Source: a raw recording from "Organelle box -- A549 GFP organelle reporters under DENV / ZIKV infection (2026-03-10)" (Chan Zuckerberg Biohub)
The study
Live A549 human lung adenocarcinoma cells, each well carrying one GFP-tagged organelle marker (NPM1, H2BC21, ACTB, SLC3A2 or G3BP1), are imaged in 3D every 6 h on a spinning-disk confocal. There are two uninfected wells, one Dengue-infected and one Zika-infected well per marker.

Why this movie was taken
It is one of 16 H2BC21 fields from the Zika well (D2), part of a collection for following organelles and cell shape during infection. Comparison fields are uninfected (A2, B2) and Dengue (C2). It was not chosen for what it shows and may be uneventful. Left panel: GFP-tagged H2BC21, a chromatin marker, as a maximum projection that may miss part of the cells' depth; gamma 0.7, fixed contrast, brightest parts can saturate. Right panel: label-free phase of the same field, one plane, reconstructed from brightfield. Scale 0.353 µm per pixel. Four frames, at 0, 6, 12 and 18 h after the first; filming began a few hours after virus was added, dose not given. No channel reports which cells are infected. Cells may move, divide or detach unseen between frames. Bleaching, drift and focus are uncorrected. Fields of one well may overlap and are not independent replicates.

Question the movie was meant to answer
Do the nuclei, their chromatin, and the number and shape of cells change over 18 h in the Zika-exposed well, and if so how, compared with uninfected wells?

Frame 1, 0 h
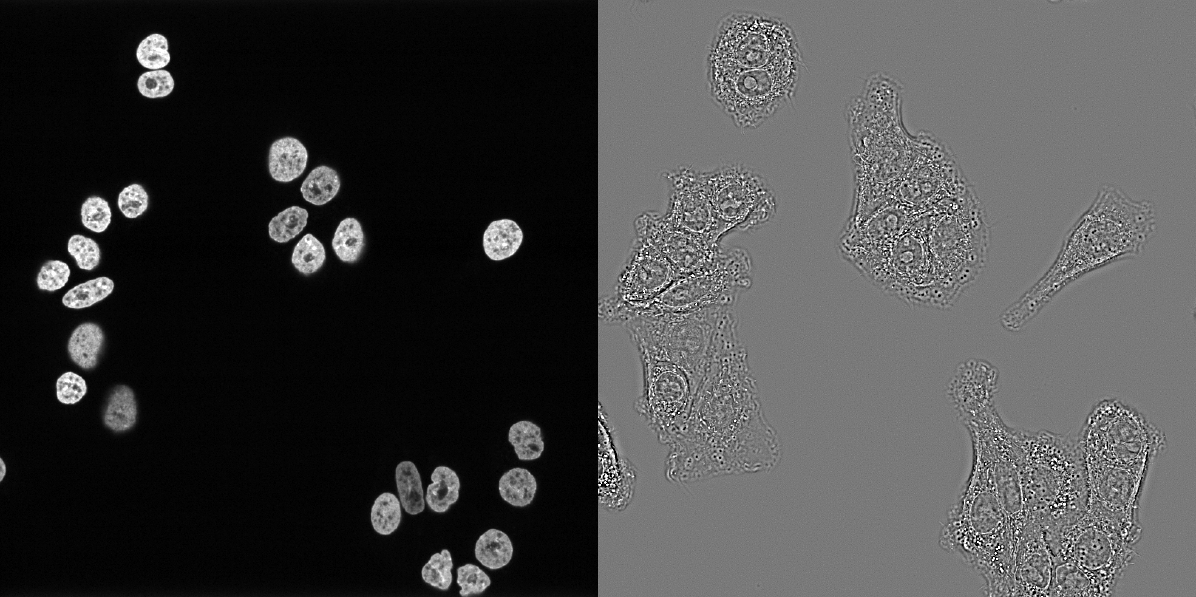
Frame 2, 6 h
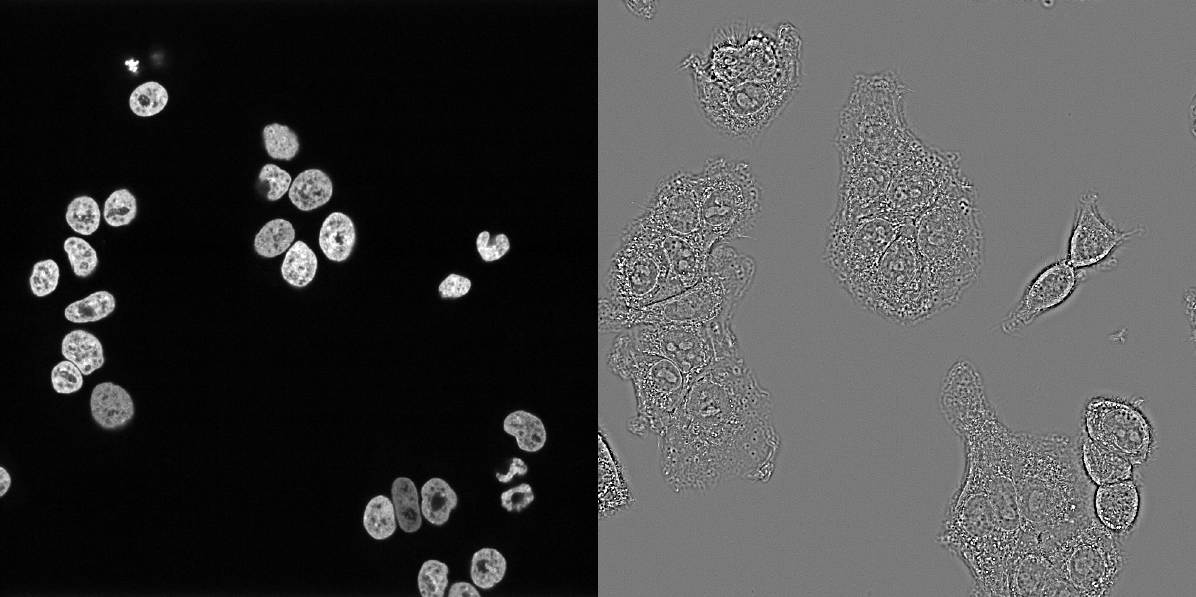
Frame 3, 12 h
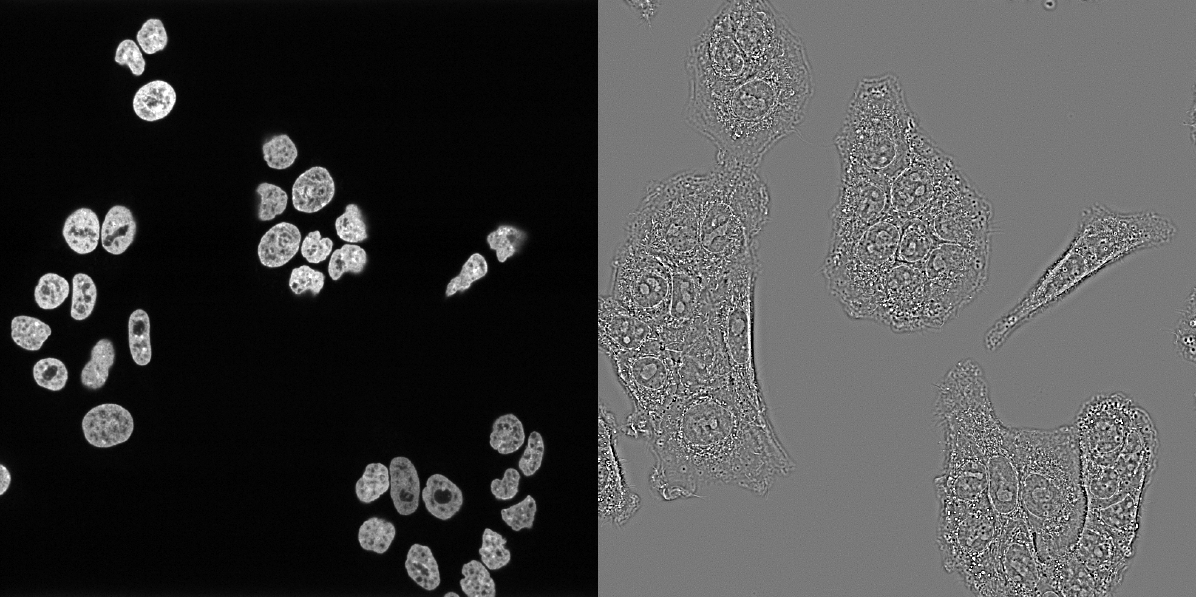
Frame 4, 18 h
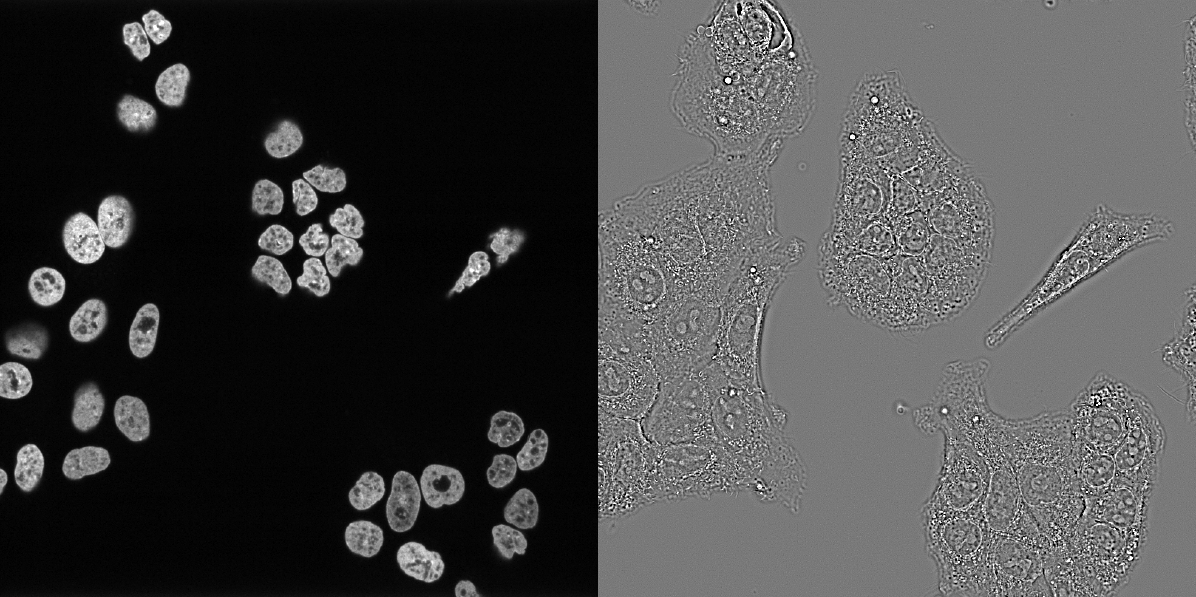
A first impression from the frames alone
The divided elongated cell regains its mother's spindle outline with two crumpled nuclei in tandem: possible failed or regressed cytokinesis. At 6 h two compact lobes, each with a nucleus, meet at a narrow neck. At 12 and 18 h the pair occupies one smooth spindle close to the mother's 0 h position, axis and shape, and I see no clear border between the nuclei at this resolution. The notes call this an aligned pair of cells. It could also be one binucleate cell whose furrow reopened, or sisters that fused or overlap. A shared narrow cytoplasm could explain why both nuclei stay crumpled. Regression is a guess: one phase plane can hide a border, and sisters can respread along the mother's old adhesion track without any defect. No infection link can be made.

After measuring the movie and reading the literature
Divided cell pair refills its mother's outline
One isolated lung cancer cell in the Zika well divides and its two daughter nuclei later sit in one outline much like the mother's; one uninfected dividing cell did the same, and these images cannot tell whether the pair is two cells or one cell with two nuclei.

Two cells versus one binucleate cell was not decided: the test that would decide it, a membrane marker, a z-stack or frames minutes apart, is not available.

What is seen, in one pair: the isolated elongated cell right of the central island divides between 0 and 6 h. At 6 h two lobes, each with a decondensed nucleus, meet at a pinch, with no H2BC21 bridge. At 12 and 18 h both nuclei lie in one spindle-shaped outline close to the mother's in area, length and axis, overlap 0.74. The nuclei become lobed and their gap shrinks from 8.2 to 1.6 µm. The observation stands.

The outline needs no defect. In the one uninfected dividing cell measured, uninfected2_14, the same overlap is 0.75 and 0.72. A paper on Ras and mitosis states that daughters normally re-occupy the mother's footprint (PMC7614879), although it finds that active Ras weakens this and A549 carry mutant KRAS.

The missing border is the only argument for failure, and it is weak but not empty. A directional ridge measure finds a visible sister-like border in uninfected1_7 at 12 h (ratio 1.9) and finds none in the target (0.91, 1.23), which lies in the border-free range of about 0.7-1.4. That goes against two cells. But the same measure misses the uninfected1_7 contact at 6 h (0.75) and uninfected1_5 at 12 and 18 h (1.4, 1.1). In uninfected1_5, the only pair visibly separate beforehand, two cells share one outline from 6 h, with a short line between the nuclei at 12 and 18 h. Pairs in uninfected2_14 and ZIKV_2 look similar, but they are not independently known to be two cells.

Imaging could produce the appearance: one phase plane can miss an oblique contact, the GFP maximum projection flattens overlap, and frames are 6 h apart. Blur could explain the GFP rise in the gap at 18 h.

I put ordinary respreading at about 70%, regression or re-fusion at 22%, overlap at 8%. These are judgements. Why the nuclei are crumpled is untested; low-solidity nuclei are common in uninfected1_5 (21-41%) and rare in uninfected2_14 (0-9%), against 0-19% here.

No Zika link can be made: one pair and no infection channel. Published Zika mitotic defects in neural progenitors are lagging chromosomes, multipolar spindles and progeny death (PMC5180086), not seen in this pair. The record has no paper. Furrow regression is known elsewhere (PMC5412395), so even the rival would be a known kind of event. Interest is low.

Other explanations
1. Furrow regression after 6 h or sister re-fusion, giving one binucleate cell: about 22%. For: no border seen, common outline, converging nuclei, a visible border in the comparable pair of uninfected1_7. Against: near-complete pinch with interphase-like nuclei and no chromatin bridge at 6 h; the border measure misses known contacts. Not excluded. 2. One sister partly overlapping the other: about 8% as main cause; the upper nucleus is partly out of focus, which could mean a different height. 3. Tracking error: very unlikely; the pair is isolated in each frame, though frames are 6 h apart. 4. Crumpling caused by a shared narrow cytoplasm: untested. Low-solidity nuclei are common in uninfected1_5 (21-41% below 0.93, v 0-19% here) but rare in uninfected2_14 (0-9%), so fields vary widely (crude watershed counts). 5. Zika effect: unsupported; one pair, no infection channel.

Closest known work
Nearest: PMC7614879 (opened in passages) states that daughters normally respread along retraction fibres to re-occupy the mother's footprint, and quantifies it by Jaccard similarity in MCF10A; same behaviour and a similar measure. Different: cell line, 6 h sampling. It reports that RasV12 lowers footprint similarity, and A549 carry mutant KRAS (established knowledge), so the good overlap here is not what that paper alone would predict. Nothing is left as new beyond one example in A549. PMC5412395 (opened in passages): review; time-lapse shows furrow regression making binucleate cells under v-Src; regression is seen there, not here. PMC5180086 (opened in passages): H2B live imaging of Zika-infected neural progenitors with laggards, multipolar mitoses and progeny death; furrow regression not in the passages read. PMC5303270 (opened by keyword): no match for cytokinesis or binucleate. PMC3841192, PMC5192180: abstracts only.

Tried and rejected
First 18 h outline mask merged with a neighbouring island; redone in an isolated box. Undirected minimum-cost ridge path: border-free cytoplasm, neighbours and target overlap (target gap 15.4-20.8; mother windows 11.4-18.0; uninfected1_5 at 6 h 10.0-17.8; ten neighbour pairs 15.3-23.6; open notch 26.5). Directional version detects the uninfected1_7 border but misses other contacts; nuclear rims may also raise it (uninfected2_14 1.5 at 6 and 12 h). Corrected after review: uninfected2_14 and ZIKV_2 pairs are not independently known to be two cells, so they are not used as proof that borders hide; nuclear parting by 18 h in uninfected2_14 is only suggestive. The 0.4 µm neck value is a method artefact. GFP integrals of the upper nucleus fall (478, 409, 334) but focus, bleaching and saturation are uncorrected, so no DNA-content claim. ZIKV_2 bottom pair is cut by the frame edge. Searches for Zika cytokinesis failure found no match.

